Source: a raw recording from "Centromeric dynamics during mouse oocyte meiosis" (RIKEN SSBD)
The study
Confocal time-lapses of mouse oocytes in meiosis, concerned with SUMO, PIAS ligases, Sgo2 and PP2A at centromeres, and with centromeric cohesion.

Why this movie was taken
It is one recording of several, not chosen for what it shows, and may be uneventful. The oocyte expresses mNeonGreen-PIAS(dn)-Rec8f-CENP-C: dominant-negative PIAS tethered to kinetochores through what is, by its name, a cleavable Rec8 fragment. Companion movies use a version named non-cleavable, Rec8f(nc). Left: fluorescence, a maximum projection of 10 planes 2.6 µm apart; green is the mNeonGreen fusion, magenta is H2B-mCherry (chromosomes). Right: transmitted light, middle plane only. 0.119 µm per pixel, field 30 µm; 161 frames about 5.86 min apart, 0 to 937.1 min. The stage at the first frame is not recorded, and no treatment time is given. Whole-field jumps are probably microscope re-centring. Images are smoothed, gamma 0.8, with one fixed contrast per channel, so a weak channel can show mostly background. Bleaching is uncorrected; one frame is missing and black. Depth is lost in the projection.

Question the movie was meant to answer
In an oocyte carrying the cleavable tether, how do the chromosomes and the green fusion signal behave over time?

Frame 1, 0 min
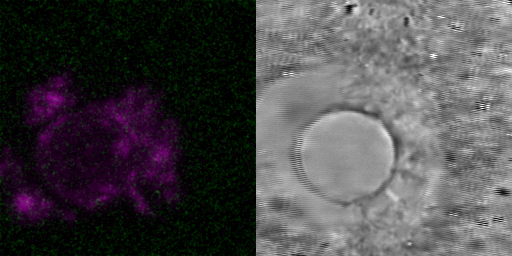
This is a fully grown mouse oocyte still arrested in prophase I. Its germinal vesicle is intact, with a smooth nucleoplasm beside granular cytoplasm and a single round nucleolus about 11 µm across. H2B-mCherry marks decondensed chromatin draped around the nucleolus, with denser clumps that are probably clustered pericentromeric heterochromatin; no individual bivalents have condensed yet.

On resumption, Cdk1 activation normally breaks down the nuclear envelope, the chromosomes condense into 20 bivalents, and a spindle aligns them. Separase then cuts Rec8 along the chromosome arms, parting homologues, while Sgo2-PP2A keeps pericentromeric Rec8 dephosphorylated and uncut, so sister chromatids stay joined until meiosis II. PIAS ligases attach SUMO to target proteins, and the study asks how this bears on centromeric protection.

Here CENP-C should carry dominant-negative PIAS to kinetochores, and the Rec8 fragment should let separase release it. If so, paired kinetochore spots should appear and then fade around anaphase I, although bleaching or loss of CENP-C binding could also dim them, which the non-cleavable version helps to test.

For now the fusion forms no centromeric foci. The mNeonGreen signal is a very faint haze, about twice as strong over the cytoplasm as over the germinal vesicle. The fusion may therefore be present but largely kept out of the nucleus, although cytoplasmic autofluorescence could give the same pattern.

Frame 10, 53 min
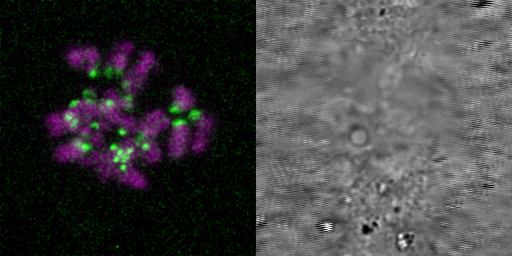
The oocyte has resumed meiosis: the germinal vesicle broke down between 23 and 35 min, as Cdk1 activation would cause. The envelope outline and large nucleolus, still intact at 23 min, are already dissolving at 29 min, when the chromatin shell around the nucleolus has shrunk to roughly half its width. Both are gone by 35 min, leaving a body of about 2 µm that may be a nucleolar remnant. Chromatin freed from the nucleolar surface drew together and condensed into separate, thick chromosomes, probably bivalents, by 47 to 53 min. They are not yet aligned.

The mNeonGreen fusion appeared faintly at 35 min and brightened into sharp foci by 47 min. Many lie at chromosome ends, where mouse telocentric chromosomes carry their centromeres, and several are still clustered. CENP-C targeting therefore seems to work. Loading so soon after breakdown fits a fusion held in the cytoplasm that reached centromeres once the envelope opened, though Cdk1-enhanced CENP-C binding or new synthesis could contribute. The foci show no loss so far, as expected before separase activates.

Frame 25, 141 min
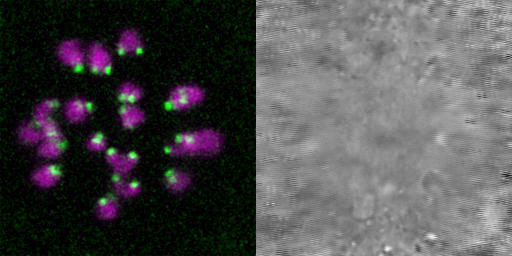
The oocyte is in early prometaphase I, with its bivalents separating from one another but not yet aligned. Clumped at 70 min, they form a loose ring around a chromosome-poor interior by 82 to 94 min. They then keep spreading, from about 17 by 20 µm at 53 min to 22 by 24 µm now, and shorten from rods to compact bodies about 3 to 4 µm across as condensation continues.

The centromere clusters have resolved with them, and many bivalents now carry two fusion foci, probably one per homologue. Most outer bivalents point these foci inward, both on the same side, so they are probably not yet bioriented. In other mouse oocytes, a central microtubule mass pushes chromosome arms outward before bipolarity; that fits here, but microtubules are unlabelled.

The foci remain bright at centromeres and homologues remain joined, consistent with an uncut tether and inactive separase.

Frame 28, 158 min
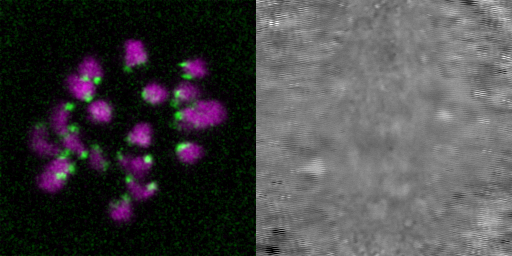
The oocyte remains in prometaphase I, and its bivalents are now being rearranged rather than spread further. The set still spans about 22 by 23 µm, so the expansion has paused while individual bivalents change neighbours. Two stacked near the middle move from about 2.7 to 5 µm apart by 146 min and stay apart, and two overlapping outer bivalents resolve into separate bodies by 152 min. Such independent movement fits microtubules pushing arms and engaging kinetochores, though neither is directly visible.

Most outer bivalents still direct their fusion foci inward, and no plate forms. One now points two elongated foci toward the centre, perhaps kinetochores stretched by microtubules or smeared by movement during the scan. A lower central bivalent has foci at opposite sides, possibly early biorientation.

Some interior foci dim between frames, but bright ones persist elsewhere, so rotation or depth is likelier than tether cleavage. Homologues show no separation.

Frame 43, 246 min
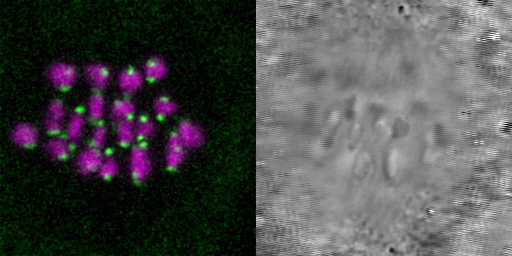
The oocyte is moving from prometaphase I disorder to biorientation, and its bivalents have begun to congress. At 176 to 187 min they still surround a chromosome-free centre, resembling the prometaphase belt known in mouse oocytes, but a few already carry fusion foci at opposite ends. From 199 to 217 min many more do so, elongating into rods with nearly parallel long axes. This shared direction suggests that a bipolar spindle has formed, pulling homologous kinetochores apart against arm cohesion, although some peripheral bivalents still look unaligned.

The set then shortens along that presumed spindle axis, from about 19 µm at 217 min to 15 µm now, while staying about 23 µm wide. Congression is the likely cause, though spindle tilting could contribute to the change in projection; no tight plate exists yet.

The fusion still marks centromeres brightly and the stretched homologues remain joined, so neither tether release nor anaphase is evident.

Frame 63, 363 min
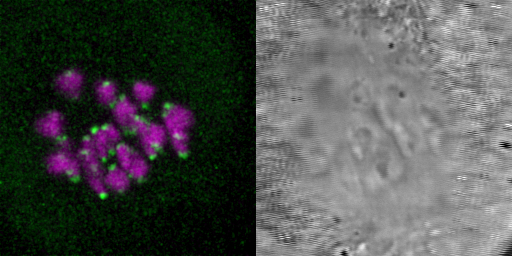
The oocyte is still in prometaphase I, and most of its bivalents are now bioriented but not gathered into a plate. From 264 to 322 min, many are rods with fusion foci at opposite ends, so homologous kinetochores are probably under opposing tension. Their shared long axis turns obliquely by about 287 to 305 min, suggesting that the unlabelled spindle rotates or tilts.

The shortening at 246 min was not sustained: the set measures about 21 by 18 µm at 287 min, so spindle tilting probably contributed more than I allowed. It then tightens to about 18 by 15 µm by 363 min, with central bivalents crowding together from 346 min. Several rounded bivalents remain outside, mostly on one side, either unaligned or displaced by the oblique view.

About 5.5 h after breakdown, homologues remain joined, so separase is probably still inhibited, fitting the hours-long prometaphase known in mouse oocytes. The fusion foci stay clear, but their contrast has slipped by about a fifth since 258 min while diffuse signal in the cytoplasm has risen. Companion oocytes with the non-cleavable tether also fade in meiosis I, so bleaching or weakening centromeric retention is likelier than early cleavage; the growing haze suggests that the oocyte is still making the fusion.

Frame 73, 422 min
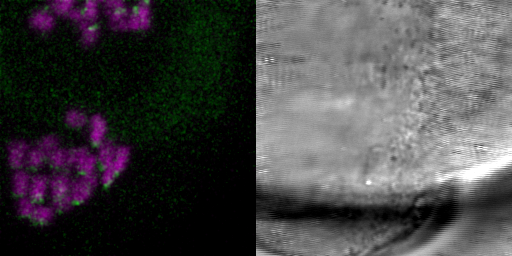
The oocyte has entered anaphase I between 410 and 416 min, so APC/C has probably triggered separase to cut arm cohesion. Through 410 min homologues stay joined: bivalents are rods with fusion foci at opposite ends, parallel to fine striations that are probably spindle fibres and turn oblique by 410 min. They never form a tight plate in this projection, so some may have been unaligned at onset, which mouse oocytes are known to tolerate.

At 416 min the chromosomes have already parted into two groups, still close together, and the whole complement has lengthened to about 25 µm. At 422 min the groups are clearly apart, with a gap of about 7 µm that two trailing chromosomes narrow. One set, partly out of view, lies inside the oocyte; the other reaches the cortex, where a polar body would form. One trailing chromosome has its centromere leading and its arms behind.

Foci persist in both masses, so tether release is not complete. Their contrast falls from 398 min, slightly before homologues part, and is about half its 387 to 392 min level at 422 min. H2B dims too, by roughly a fifth, so depth explains part of this; separase cutting the tether could explain the rest, but not the fading before onset unless cleavage begins before visible separation.

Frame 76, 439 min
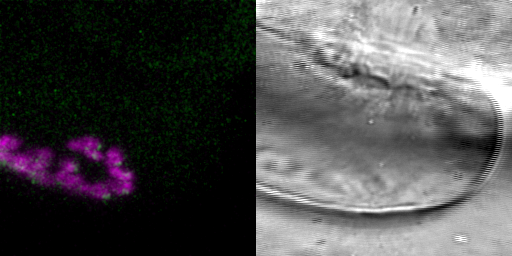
The oocyte is extruding its first polar body: anaphase I is flowing into cytokinesis, probably through an actomyosin ring constricting around the spindle midzone. Between 422 and 433 min the main chromosome sets move from about 11 to 19 µm apart, mostly by 428 min. A rounded cortical bulge grows around the outer set. By 439 min a boundary separates it from the oocyte, crossed by fine striations that are probably midzone microtubules; whether the furrow has closed is unclear.

The two laggards still trail at 428 min but have merged into the polar-body set by 433 min, so they were delayed, not left behind. That set packs into a looped mass as its chromosomes crowd together. The inner set then leaves view as the field shifts.

Fusion foci are now sparse, at about a third of their contrast half an hour before anaphase, although H2B in the polar-body set has brightened again; they are weak in the inner set by 433 min too. Separase releasing the tether would give this, and depth alone would not. However, companion oocytes with the non-cleavable tether also lose roughly half their focal contrast across anaphase I. Crowding, falling CENP-C binding or bleaching could therefore account for much of the loss, and some foci remain.

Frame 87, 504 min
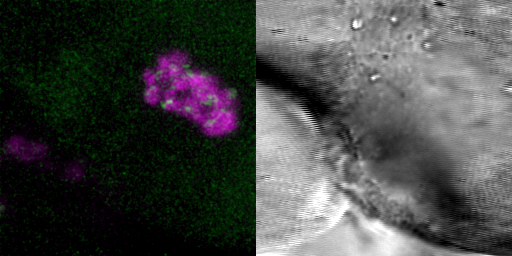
The oocyte is finishing first polar-body extrusion, and its retained chromosomes have gathered into a compact set, as expected on the way to meiosis II. A deep cleft separates polar body from oocyte by 463 min, though final abscission cannot be judged. The polar body, at least 28 µm across in this plane, looks large. By 486 min a rounded bulge lies at its edge near the oocyte, perhaps a bleb.

Inside the polar body, the chromosome chain stretches into a dumbbell by 463 min, then parts into two main groups and a smaller one by 480 min. Residual microtubules or loose packing could disperse them; the markers do not show whether sister chromatids separated.

The oocyte set re-enters view from 475 to 480 min and is mostly visible by 498 min. At 504 min it measures about 12 by 6 µm, lies roughly parallel to the polar-body boundary and carries many small fusion foci, with about half their contrast before anaphase I. Polar-body foci keep fading and are weaker than these by 498 min, although depth may differ. Any tether release was therefore incomplete, or intact fusion has reloaded in the oocyte. Diffuse signal in the oocyte could supply it and is much fainter in the polar body. That signal was already building during prometaphase I, so most of it is probably newly made fusion rather than fragments released at anaphase.

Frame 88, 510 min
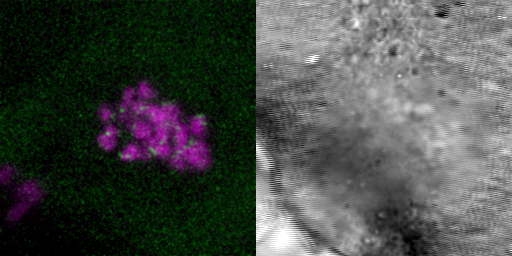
The oocyte's retained chromosomes are loosening from their post-anaphase clump, probably as the meiosis II spindle begins to assemble around them. The set was about 12 by 6 µm at 504 min and now spans roughly 14 by 8 µm. Several rounded chromosomes project from its edge with gaps between them. They remain condensed with no sign of a nucleus reforming, as expected when an oocyte passes directly from meiosis I to II. Rotation of the set could account for some of this apparent spreading, so one interval cannot settle it.

The fusion still forms small foci across these chromosomes. One outlying chromosome appears to carry two foci about 1 µm apart at its outer edge, possibly the paired sister kinetochores of a dyad, although the weak signal prevents a firm assignment. The polar-body chromosomes in view show no clear foci, but they are dim and probably poorly sampled in depth. These foci still cannot distinguish surviving tether from reloaded fusion.

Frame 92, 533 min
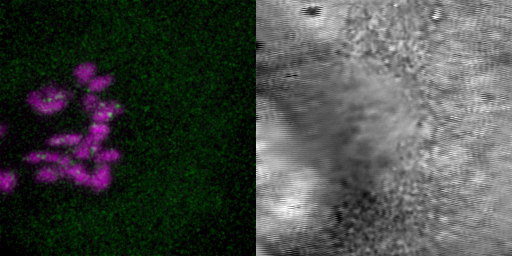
The oocyte's dyads are now in early meiosis II, separating from one another as a spindle probably assembles. The loosening at 510 min is real: gaps open through 521 and 527 min, when the set spans about 15 by 14 µm, too much for rotation alone. A smooth, granule-poor zone beside the chromosomes carries fine striations by 533 min, probably spindle fibres. Several chromosomes now lie as rods roughly parallel to them, while others form an irregular column across that axis, perhaps the start of alignment.

Many chromosomes consist of two H2B-marked lobes meeting at a fusion focus, most clearly at 527 min. In telocentric mouse chromosomes this fits sister chromatids with free arms still joined at centromeres, so pericentromeric cohesion probably survived meiosis I in these. One pair has end-on foci about 1 µm apart with a dark gap between its lobes, so it could be a stretched dyad or two separate chromatids.

The fusion persists at centromeres, with no consistent gain or loss.

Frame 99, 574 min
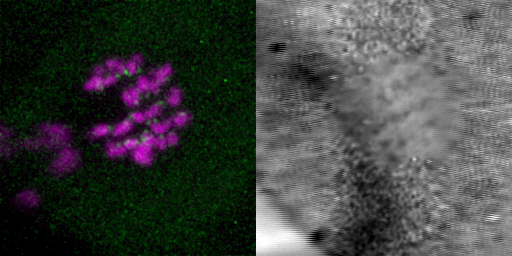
The oocyte is in prometaphase II, and its dyads are probably engaging a bipolar spindle without yet forming a plate. The column I read at 533 min as possible early alignment did not last: the dyads rearrange into an arc at 539 min and a loose ring around a chromosome-poor centre at 545 min, then fill that centre by 551 min. From 562 min many lie as rods with roughly parallel, oblique long axes, matching faint striations in the smooth zone around them. The set still spans about 13 by 13 µm, so congression is incomplete.

Several rods carry fusion foci between two H2B-marked lobes, as expected if sister kinetochores face opposite poles while centromeric cohesion holds them, although neighbouring chromosomes could overlap to give the same pattern. The foci persist without consistent loss, and no synchronous sister separation is visible.

The polar-body chromatin becomes dimmer and blurrier after 551 min, through decondensation or simply greater depth.

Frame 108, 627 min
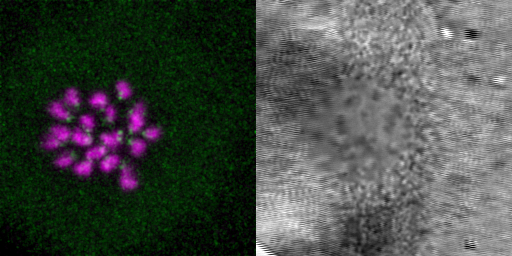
The oocyte still holds its dyads in meiosis II, and its spindle has probably tilted toward the viewing axis. Rods lie roughly parallel at 574 to 586 min, but most then look shorter and rounder, and from 609 min they form a rosette in which many outer dyads point their fusion foci inward and their arms outward. The striations in the granule-poor zone fade over the same period, leaving a rounded area dotted with dark bodies, probably chromosomes crossing the middle plane.

A metaphase II plate seen from one pole would look like this, but so would a prometaphase ring with arms pushed outward; the projection hides which. The set spans about 14 by 13 µm, but if the view is polar, that width no longer shows incomplete congression.

About 17 to 20 bodies can be counted, closer to 20 dyads than 40 separate chromatids, so centromeric cohesion probably persists in most. The fusion remains at centromeres, some as close pairs, without synchronous loss.

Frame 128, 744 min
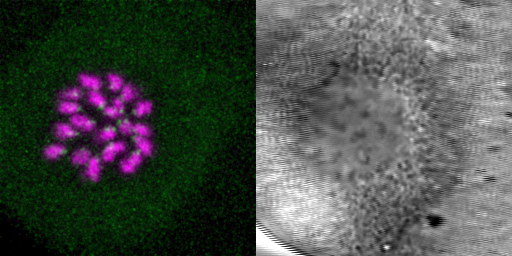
The oocyte is holding its dyads in a steady arrangement, probably approaching or already in metaphase II arrest, where Emi2 normally restrains APC/C and keeps separase off until fertilisation. The rosette persists for almost two hours without opening into two sets. Its individual dyads still shift among neighbours, and its outline rounds up by 726 min to about 13 by 13 µm, so the spindle may still be adjusting their positions.

The polar-view reading gains weight. Bodies fill the centre instead of leaving a ring, and at 703 min many dark bodies lie across the granule-poor zone in the single middle plane, as a flat plate facing the viewer would. Depth still cannot be measured.

About 20 bodies remain countable, so most sister chromatids probably stay joined. Fusion foci persist at the inward ends of many dyads and hold a steady average contrast from 644 to 744 min, so nothing suggests further tether release. The diffuse cytoplasmic signal keeps rising slowly, as continued synthesis would produce, and exchange with that pool could help maintain the foci. A dim chromatin body seen apart at 644 min is probably polar-body material.

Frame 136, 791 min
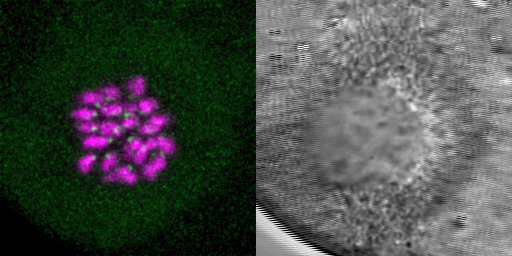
The oocyte still holds its dyads in the rosette, as expected if APC/C stays restrained at or near metaphase II, but the arrangement is dynamic. The set remains about 12 to 14 µm across with no lasting expansion. A dyad at the edge at 744 to 750 min is drawn back toward the group by 761 min, while another projects from the opposite side at 767 to 773 min and rejoins by 785 min. Such excursions fit microtubules still adjusting chromosome positions, although spindle rocking could add to them.

By 785 to 791 min bodies crowd and overlap on one side, and the dark bodies in the granule-poor zone grow less distinct, with faint oblique streaks at 785 min. A slight spindle tilt or shifted focal plane could explain both; neither shows anaphase.

The fusion remains visible at many inward dyad ends and as close central pairs, with no progressive loss. Roughly 18 to 20 bodies remain countable despite overlap, suggesting that most sisters stay joined.

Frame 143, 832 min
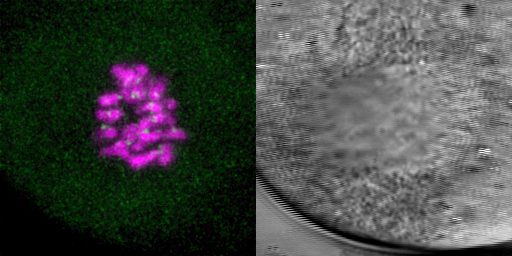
The oocyte's meiosis II spindle is probably tilting, so that its chromosome group, last seen nearly face-on, is now viewed more obliquely. The rosette holds through 808 min, about 13 µm across, then narrows to about 10.5 µm by 832 min, while its other dimension stays near 12 to 12.5 µm. One-sided narrowing with crowding fits a disc turning toward edge-on, although further congression could contribute. The granule-poor zone lengthens along the narrowing direction and carries faint streaks, as if spindle fibres were returning to the plane. This supports the earlier polar-view reading.

At 820 min a chromosome-poor slot separates a short file of four or five bodies from the rest. It is smaller at 826 to 832 min and does not divide the set into two equal groups, so this is not anaphase II.

The fusion remains at centromeres, many foci now lying over overlapping chromatin. Overlap makes counting unreliable, so isolated sister separation cannot be excluded.

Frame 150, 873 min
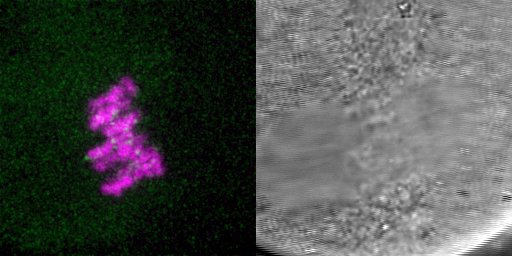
The oocyte's meiosis II spindle has swung into side view, showing a nearly edge-on metaphase-like plate. The chromosome set narrows from about 10.5 µm at 832 min to 6 to 7 µm by 861 min, yet stays about 13 to 14 µm long. The striated, granule-poor zone now extends on both sides, so this is the first clear view of a bipolar spindle with chromosomes at its middle. This strongly supports the earlier polar-view reading, although congression may also contribute: the file of offset bodies, still distinct at 843 min, has joined the column by 855 min.

Rods lie roughly parallel to the spindle fibres, with many fusion foci near mid-plate, as expected for dyads held at their centromeres. One rounded body projects toward one pole at 861 to 867 min and is back against the plate by 873 min; it could be a misaligned dyad or a single chromatid.

The set does not divide, and the weak foci persist without synchronous loss, consistent with metaphase II arrest and inactive separase.

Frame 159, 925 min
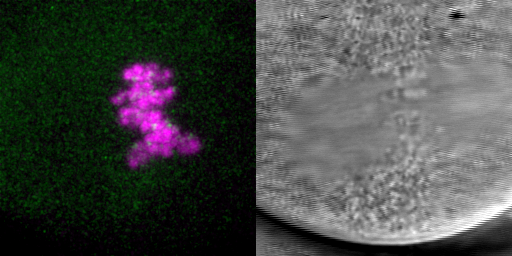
The oocyte is holding a side-on metaphase II plate, as expected if APC/C and separase remain restrained, but chromosomes at one end of it are still restless. Striated spindle persists on both sides and lies roughly parallel to the nearby cortex, as is usual for mouse metaphase II spindles. The set tightens into a column about 12 µm long and 6 to 7 µm wide by 902 to 908 min, so the plate shows no progressive opening.

One body projects toward a pole at 879 to 890 min and is back in the plate by 902 min, probably a weakly aligned dyad being repositioned. At 914 to 925 min two dimmer arms splay toward opposite poles from the same end. They could be one dyad's separating sisters, but their fusion foci seem to lie mostly inward, whereas centromeres should lead poleward movement; outward-pointing arms of joined dyads fit better.

The weak fusion foci remain near mid-plate without synchronous loss, consistent with no second release of the tether.

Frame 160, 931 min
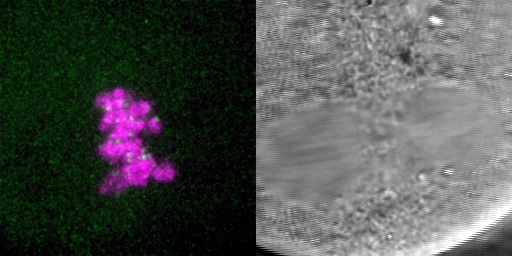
The oocyte still holds a side-on metaphase II plate, and the whole group moves with the cortex, so the shift comes from the field rather than poleward migration. The set remains about 12 to 13 µm long with striated spindle on both sides, and no central gap opens, so there is no sign of anaphase II.

Individual chromosomes at the edges remain mobile. One of the two splayed bodies at the cortical end now looks rounder, brighter and more sharply set off from the plate, probably because it turned or came into better depth; its partner stays dim and elongated. They have not moved clearly farther apart, which supports projecting dyad arms over progressive sister separation.

Elsewhere, a small body stands slightly off the plate with a fusion focus on its outer side. A centromere leading poleward would fit a pulled dyad or a prematurely separated chromatid, and one interval cannot distinguish them. Other weak foci persist over the plate, giving no evidence of synchronous tether release.

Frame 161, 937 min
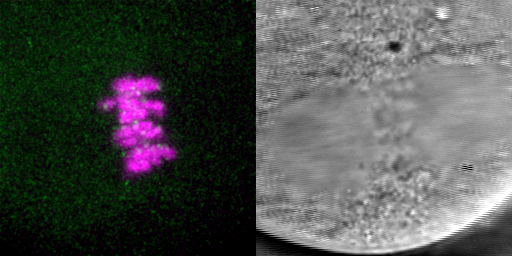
The oocyte ends the recording still holding a metaphase II plate, and its chromosomes are drawn in more tightly than at 931 min. Both bodies splayed at the cortical end are back at or against the plate within one interval, further evidence against progressive sister separation there. The column is about 12 µm long and mostly 6 µm wide, with striated spindle on both sides. Its narrow gaps run along the spindle axis, between neighbouring rods, rather than splitting the plate into two sets, so this is not anaphase II.

The small body with an outer focus is no longer distinct; a body at its level now lies against the plate. On the opposite side, a small, dim body projects poleward with its fusion focus near its outer end. It could be a pulled dyad or a lone chromatid, so isolated cohesion loss remains possible.

Weak foci persist elsewhere. The fusion thus faded slowly through prometaphase I, faster around anaphase I, and then remained detectable at centromeres without a second synchronous loss; surviving and reloaded tether cannot be distinguished.

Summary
In this oocyte, Cdk1 activity probably drove entry into meiosis and condensation, and spindle forces then oriented chromosomes held together by cohesin. The germinal vesicle broke down between 23 and 35 min, and the CENP-C-targeted fusion formed centromeric foci by 47 min. Bivalents spread apart, and from about 199 min many bioriented, with foci at opposite ends, though no tight plate formed in projection (363 min).

Homologues separated between 410 and 416 min, as expected when APC/C frees separase to cut arm cohesin. A polar body with a deep cleft had formed by 463 min. The fusion faded slowly through prometaphase I and faster around anaphase, but was detectable on the retained chromosomes when they returned to view by 498 min.

Without visibly reforming a nucleus, these chromosomes loosened from 510 to 533 min, many as two-lobed dyads. They held a roughly 20-body rosette until about 808 min, which turned into a side-on plate by 861 min. No anaphase II followed by 937 min, consistent with metaphase II arrest.

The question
Partly answered. Homologues separated in anaphase I, while most sisters apparently stayed joined: two-lobed dyads at 527 to 533 min and about 20 bodies at 791 min, although overlap and projection limit counting. Fusion foci lost about a fifth of their contrast from 258 to 363 min, fell to about a third of their 387 to 392 min level by 439 min, then settled near half on the retained chromosomes from 504 min. The faster fall fits separase releasing some tether. It is not proof: fading began before homologues parted, and two companion oocytes with the non-cleavable tether also fade in meiosis I and lose roughly half their contrast across anaphase. Bleaching, depth, crowding and changed CENP-C binding remain possible, and persistent foci could be uncut or reloaded fusion. The movie shows neither cleavage directly nor any effect of dominant-negative PIAS; these need more non-cleavable oocytes imaged at matched settings, and fusion-free controls.

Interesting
1. Anaphase I began without a tight plate, and two chromosomes trailed (422 to 428 min). Checkpoint control may tolerate misalignment, or the fusion may disturb attachments. I am confident of the laggards, less so of misalignment because the spindle was oblique. Imaging labelled microtubules and Mad2, with uninjected controls, would test this.

2. At 937 min a small, dim body projects poleward with its focus near the outer end. It could be a pulled dyad or a lone chromatid after local cohesion loss; my confidence in the latter is low. Chromosome spreads with centromere staining and chromatid counts would decide.

3. Diffuse mNeonGreen signal in the cytoplasm climbs from about 120 min, roughly triples before anaphase I, shows no clear step across it and is higher still by about 740 min. Non-cleavable oocytes show a rise too. Continued synthesis therefore explains it better than released fragments, although a small released share or autofluorescence could hide in it. I am fairly confident of the rise, less so of its origin. Western blotting before and after anaphase I would reveal cut product; photobleaching centromeric foci in meiosis II would test reloading.

